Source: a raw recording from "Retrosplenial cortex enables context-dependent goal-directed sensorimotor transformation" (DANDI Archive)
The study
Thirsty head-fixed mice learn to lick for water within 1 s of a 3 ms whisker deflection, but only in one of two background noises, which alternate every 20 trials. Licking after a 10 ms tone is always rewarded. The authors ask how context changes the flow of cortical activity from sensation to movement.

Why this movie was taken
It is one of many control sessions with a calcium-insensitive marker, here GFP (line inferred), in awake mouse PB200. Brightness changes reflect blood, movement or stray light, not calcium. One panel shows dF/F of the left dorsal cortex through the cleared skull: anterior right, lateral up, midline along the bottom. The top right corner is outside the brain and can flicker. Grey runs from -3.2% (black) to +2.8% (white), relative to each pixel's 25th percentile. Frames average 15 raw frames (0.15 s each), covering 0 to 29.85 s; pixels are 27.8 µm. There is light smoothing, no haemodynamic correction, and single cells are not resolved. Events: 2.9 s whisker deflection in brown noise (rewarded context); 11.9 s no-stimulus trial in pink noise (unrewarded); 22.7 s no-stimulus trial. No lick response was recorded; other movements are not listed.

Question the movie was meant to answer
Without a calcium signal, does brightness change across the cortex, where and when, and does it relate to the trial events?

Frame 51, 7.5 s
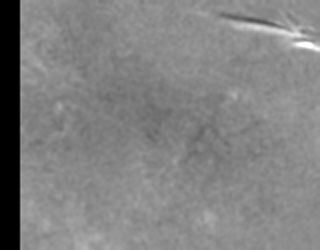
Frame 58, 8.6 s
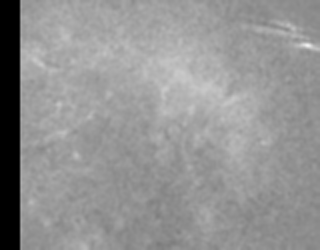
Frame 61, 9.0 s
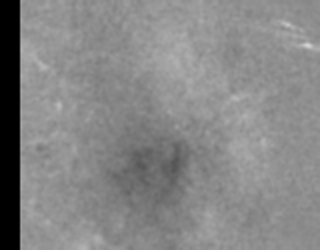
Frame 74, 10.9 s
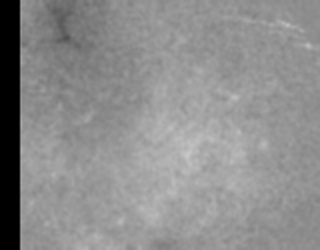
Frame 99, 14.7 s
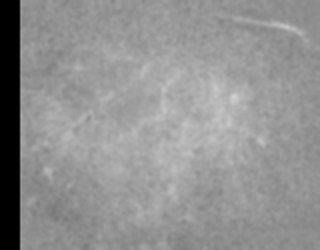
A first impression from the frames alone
Posterior-medial filling follows brain shifts; fillings without a shift spare it. Seen: after the shifts near 7.8, 12.5, 18.0 and 25.9 s, the posterior-medial part darkens (9.0-9.3, about 13.5-14.1, 19.5, 27.2 s). The fillings near 21.6-22.1 and 29.6-29.9 s, with no visible shift, darken anterior-lateral tissue while the posterior-medial part stays bright with a clear edge. The notes list these fillings but not this split. Established: body movement raises blood volume in somatosensory cortex. Inference: there may be two vascular programmes. Whole-body or limb movements would displace the brain and fill limb cortex; facial movement or arousal would fill orofacial cortex without displacing it. If so, regressing out one global blood signal would not remove both. Only four shifts and two clear no-shift fillings are available.

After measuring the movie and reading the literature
Medial blood-like darkening follows four brain shifts
In one 30-second clip of a mouse with no calcium indicator, all four scored jolts of the brain were followed about a second later by blood-like darkening over probable limb cortex, but in clips from this and other mice jolts did not reliably predict that darkening.

The test that would settle this, scoring body movement on video across the session, could not be run. The test that could be run, the other GFP clips, went against the general rule. Outside this clip, a medial-specific darkening follows 4 of 17 fillings with a brain shift and 2 of 11 without; any medial drop of 0.5% or more is as common without a shift (9 of 11) as with one (12 of 17).

Within the clip the reader saw correctly. When a mouse moves, blood enters active cortex and dims the GFP signal. After 4 of 4 scored shifts a medial patch darkens, reaching minima at 9.3, 13.95, 19.5 and 27.3 s with prominences of 0.8-1.7%. The patch keeps its shape: each map correlates at 0.72-0.89 with the mean of the others. A forepaw-S1 region placed from the paper's coordinates shows the same drop (p = 0.02). Two fillings without detectable shift darken lateral cortex by 1.3-1.4% and leave the medial patch within about 0.1% at the lateral minimum. One of the two is cut off 0.45 s later by the end of the clip.

One correction: lateral cortex also darkens first in all four shift events, and the medial patch follows 0.75-1.5 s later. So the patterns are not exclusive alternatives.

Displacement itself is unlikely to draw the patch. It peaks after the shift signal has nearly returned, with a residual of up to about 15% of the peak, and the same map appears in PB194 (r up to 0.88). Percentile subtraction and scaling cannot make a delayed local drop. Frame averaging could, however, hide a brief shift in the two events called shift-free, and a 30 s excerpt can make a clean split by chance.

The best explanation is hyperaemia of limb somatosensory cortex after some body movements (about 0.75). This is inferred from position (about 0.6 mm from estimated forepaw S1), delay and published maps; cause and body part are untested. That displacement marks a separate vascular programme is unlikely (about 0.1): PB192 shifts often with 1 of 12 medial-specific fillings, and PB194 has two without shift. The two-map part of the reader's idea survives for this clip; the displacement rule does not survive beyond it.

The passages read in the source paper use GFP mice for trial averages only. Limb-cortex filling during running is published in PMC6893036. What remains new is the lateral-then-medial order after four brief shifts in one clip of one mouse.

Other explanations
(1) One sequence graded by movement strength or duration: AL first, limb cortex later. For: AL first in 4 of 4. Against: the 21.75 s AL filling is as large as after the two strongest shifts, yet PM stays bright. 0.35; compatible with hyperaemia.
(2) Optical artefact of displacement. For: vessel edges and brightness jumps at shift frames; a small residual offset at two of four PM minima (projection 2.1 from -0.1, 2.8 from 1.2; shift peaks 13-24). Against: delay, smooth focal patch, same map in PB194. 0.07.
(3) Chance overlap with spontaneous blood-volume waves. For: PM drops are as common without shifts outside this clip (9 of 11 versus 12 of 17); p values near 0.02-0.04, uncorrected, one null in PB192. Against: 4 of 4 with one map in this clip. 0.2 for the timing rule.
(4) Trial stimulus. Against: three of four shifts are far from any event; the 12.5 s one follows a no-stimulus trial. Under 0.05.
(5) Arterial territory rather than body map: not testable without vessel images. 0.1.

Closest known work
Nearest: PMC6893036 (opened): locomotion raises blood volume in forelimb/hindlimb S1 of awake head-fixed mice, with no change or a small decrease in frontal cortex. Same: region-specific limb-cortex filling after body movement. Differs: reflectance, running bouts of 5 s or longer in the averages; the passages read do not use brain displacement or describe lateral-then-medial order.
PMC8802326 (opened): review reproducing that map; fidgeting, whisking and body motion drive much spontaneous haemodynamics. Differs: no shift versus no-shift comparison in the passages read.
PMC12119086 (opened): GFP signals are heterogeneous over cortex; brain motion at locomotion onset has other kinematics than the GFP signal. Differs: V1 and ACC, no limb map.
PMC10592480 (opened): cortex-wide neural and haemodynamic recordings with whisking and locomotion. Differs: brain-state correlations.
PMC11931294, PMC9010417 (not opened): locomotion and haemodynamics in barrel/sensory cortex.
Left as new: only the lateral-then-medial order after brief shifts, 4 events in one clip.

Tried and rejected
Displacement as a general rule: came out against (PM-specific 4 of 17 with shift and 2 of 11 without outside this clip; any PM drop 12 of 17 and 9 of 11; PB192 p = 0.62). Hidden shifts at the two no-shift fillings: none above baseline, but 0.15 s averaging can hide brief or returning motion. Sustained displacement as the source of the patch: small residual only. Motion versus PM-AL correlation: -0.41 at 1.65 s (this clip), -0.49 at 2.1 s (PB200 second), none in PB192, wrong-sign lag in PB194.
Processing: no duplicated frames. Subtracting each pixel's 25th percentile adds a constant and cannot create a before-after difference; linear scaling clips only the opening PM amplitudes; averaging could misclassify a no-shift event. The 30 s excerpt of a 79 min recording truncates the 29.4 s event and gives few events, so sampling could have produced the clean split. GCaMP movies: uninformative. Not run: session-wide averages, pixel registration (only dF/F supplied), scoring of body video. Searches on abdomen-driven brain motion and facial-versus-body maps returned nothing on the point.

